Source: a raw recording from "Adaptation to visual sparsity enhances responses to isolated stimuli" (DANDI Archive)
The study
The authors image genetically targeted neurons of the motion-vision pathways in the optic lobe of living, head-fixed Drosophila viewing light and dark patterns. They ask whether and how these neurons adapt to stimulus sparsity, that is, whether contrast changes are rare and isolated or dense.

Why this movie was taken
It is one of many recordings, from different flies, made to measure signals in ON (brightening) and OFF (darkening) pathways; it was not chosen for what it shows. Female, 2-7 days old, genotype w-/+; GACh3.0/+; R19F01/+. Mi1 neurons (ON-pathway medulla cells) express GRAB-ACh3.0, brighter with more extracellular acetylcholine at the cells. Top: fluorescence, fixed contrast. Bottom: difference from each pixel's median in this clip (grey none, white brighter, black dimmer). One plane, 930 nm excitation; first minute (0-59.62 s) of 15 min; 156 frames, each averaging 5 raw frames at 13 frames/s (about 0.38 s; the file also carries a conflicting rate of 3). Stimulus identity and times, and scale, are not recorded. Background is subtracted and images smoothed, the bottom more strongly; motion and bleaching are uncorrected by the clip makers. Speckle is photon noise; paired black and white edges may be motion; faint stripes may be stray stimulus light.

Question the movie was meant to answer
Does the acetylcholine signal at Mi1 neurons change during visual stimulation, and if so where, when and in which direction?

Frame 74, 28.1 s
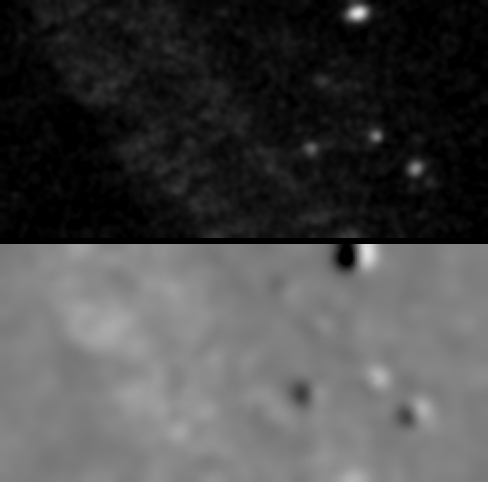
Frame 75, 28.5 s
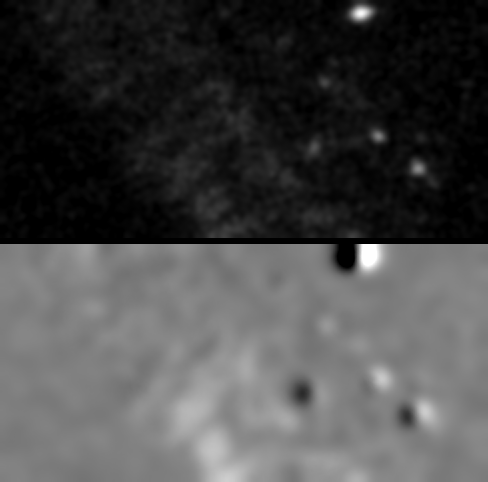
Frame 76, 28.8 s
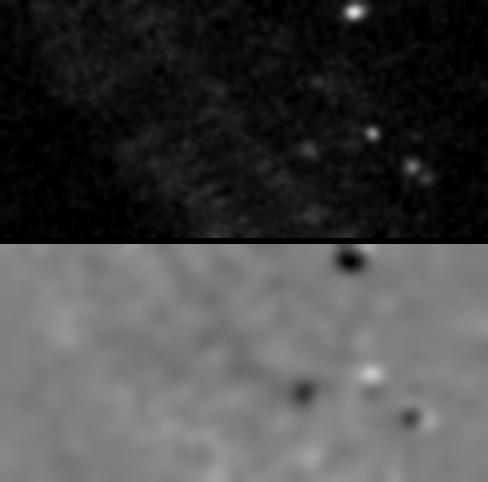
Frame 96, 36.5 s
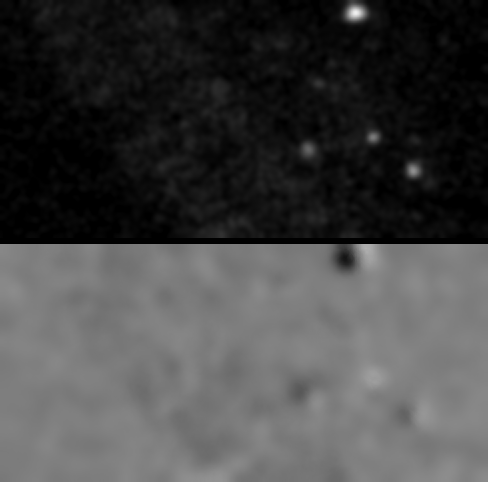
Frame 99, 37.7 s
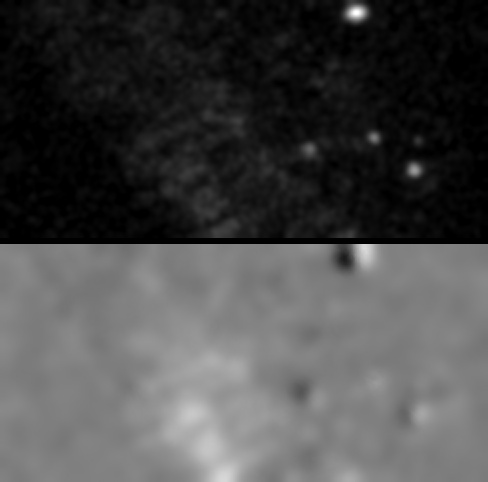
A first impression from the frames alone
Acetylcholine rises travel along the Mi1 columns and reverse direction between sweeps. Frames: the excess moves from upper to lower columns at 28.1-28.5 s, lower to upper at 37.3-38.1 s and 45.8-46.5 s, and upper to lower at 55.8-56.5 s. Each sweep takes two or three frames, and earlier columns are falling as later ones rise. Knowledge: neighbouring Mi1 columns view neighbouring points in space. Inference: edges or bars crossing the visual field in different directions evoke local release that clears before the next columns peak, so extracellular acetylcholine is spatially confined enough to keep a retinotopic map. The compact spots barely move at 45.8-46.2 s, so movement explains that sweep poorly. The notes report the same order in several other flies. The first sweep coincides with a shift of up to about four original pixels and is the least secure.

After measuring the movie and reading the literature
Acetylcholine signal sweeps across the fly's visual map
Acetylcholine rises briefly in one part of the fly's visual map after another, in four ordered sweeps that change direction, probably because edges or bars were crossing the fly's view.

The test that would settle the cause, comparison with the recorded stimulus, cannot be run: neither its identity nor its timing is in the file. What follows establishes the movement of the signal, not what drove it.

Mi1 neurons sit one per column in the fly medulla, and neighbouring columns look at neighbouring points in space (established knowledge). The first reader saw four travelling acetylcholine rises that change direction. All four of four are ordered. In registered data peak time follows position with correlations of +1.00, -0.98, -0.95 and +1.00 over 7-10 responsive bins, taking about 0.55-0.82 s to cross. Columns brighten by roughly 30-60% and mostly fall back within one or two frames.

One measurement goes against this. With the whole mask, sweep 3 loses significance, because a lower-right patch off the main band peaks late. I excluded it after seeing it; order then holds at every cut tried. Earlier periodic events, perhaps full-field flashes (inference), show no significant order in this movie, but few have enough responsive bins, and one in another fly gives a -0.87 s lag. That control is therefore weak.

Movement does not explain the sweeps: the worst shift predicts at most 6 grey levels against 32 seen, and at 45.8 s 0.3 against 32. Off-tissue pixels barely change. Averaging and smoothing blur timing and width but cannot make order reverse.

The full down-up-up-down sequence repeats in three of five other flies, including a glutamate-sensor fly. 881 has two of four ordered sweeps and 831 none, so 18 of 24 sweeps in total are significantly ordered. Sharing of time and order across four of six flies makes a common stimulus program with moving edges or bars the likeliest cause, about 90% (inference). Directions on the screen and polarity are unknown.

The claim of spatial confinement is only partly supported. On most sweep frames 2-7 of 12 bins are active, but 10 of 12 at 55.8 s. Frames last 0.38 s, images are smoothed and no scale is given, so single-column isolation is untested. The sensor may also report acetylcholine released by Mi1 itself.

The archive abstract does not describe the sweeps, and the paper was not found in searches. The nearest paper opened, PMC13211874, shows localised Mi1 calcium receptive fields and uses moving edges as probes. What remains new is the acetylcholine-sensor readout of ordered, reversing activation, which is what retinotopic columns predict: a sound observation, ordinary in kind.

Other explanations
1. Tissue movement or focus: about 0.04. For: sweep 1 coincides with the largest shift. Against: predicted changes are 5- to 100-fold too small and order survives registration. Axial shift was not measured.
2. Stray stimulus light: about 0.02. For: small off-tissue rises, up to 35% of a tiny baseline. Against: about 2 grey levels at most against 20-40 in tissue.
3. Fixed latency gradient or spread from one end: about 0.02. Against: direction reverses. A fixed delay may apply to the lower-right patch, inconsistently.
4. Spontaneous or arousal wave: about 0.02. Against: similar timing and order in 4 of 6 flies.

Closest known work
Nearest opened: PMC13211874 (passages). Same: two-photon imaging of Mi1, localised spatiotemporal receptive fields, full-field flashes, moving edges as a routine probe, retinotopic lamina-to-medulla signalling. Different: calcium rather than acetylcholine; the passages read show no map of response times along the band. Left as new: the acetylcholine-sensor readout of ordered, reversing activation.
PMC7069908 (review, passages): Mi1 is cholinergic and band-pass; CT1 terminals respond in a compartmentalised, retinotopic way. No acetylcholine sensor in the passages read.
PMC12485117 (passages): brain-wide acetylcholine imaging with odours; different modality.
PMC8371135 (abstract and introduction passages): receptive fields of T5 inputs; no acetylcholine sensor there.
PMC6079023 (search opening) and PMC8956283 (search opening) were not opened.

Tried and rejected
Whole-image shift; stray light; fixed latency gradient. My earlier claims that all six flies show opposed pairs, and that 881 and 831 follow a down-up-down-up order, were dropped: with z>=4 in each bin, sweeps 3 and 4 are not significantly ordered there. Monotonic order over the full mask in sweep 3 was rejected. Quiet windows were untestable for order. The 3 frames/s rate conflicts with 11,994 frames in 15 min, which gives 13.3 frames/s.
Processing: averaging 5 raw frames (0.38 s) limits timing and blurs width, and 4 px smoothing widens the active zone, but neither can create order that reverses between events. Subtracting a clip median cannot either. The one-minute excerpt prevents any test of later repeats. A single plane cannot exclude axial motion.

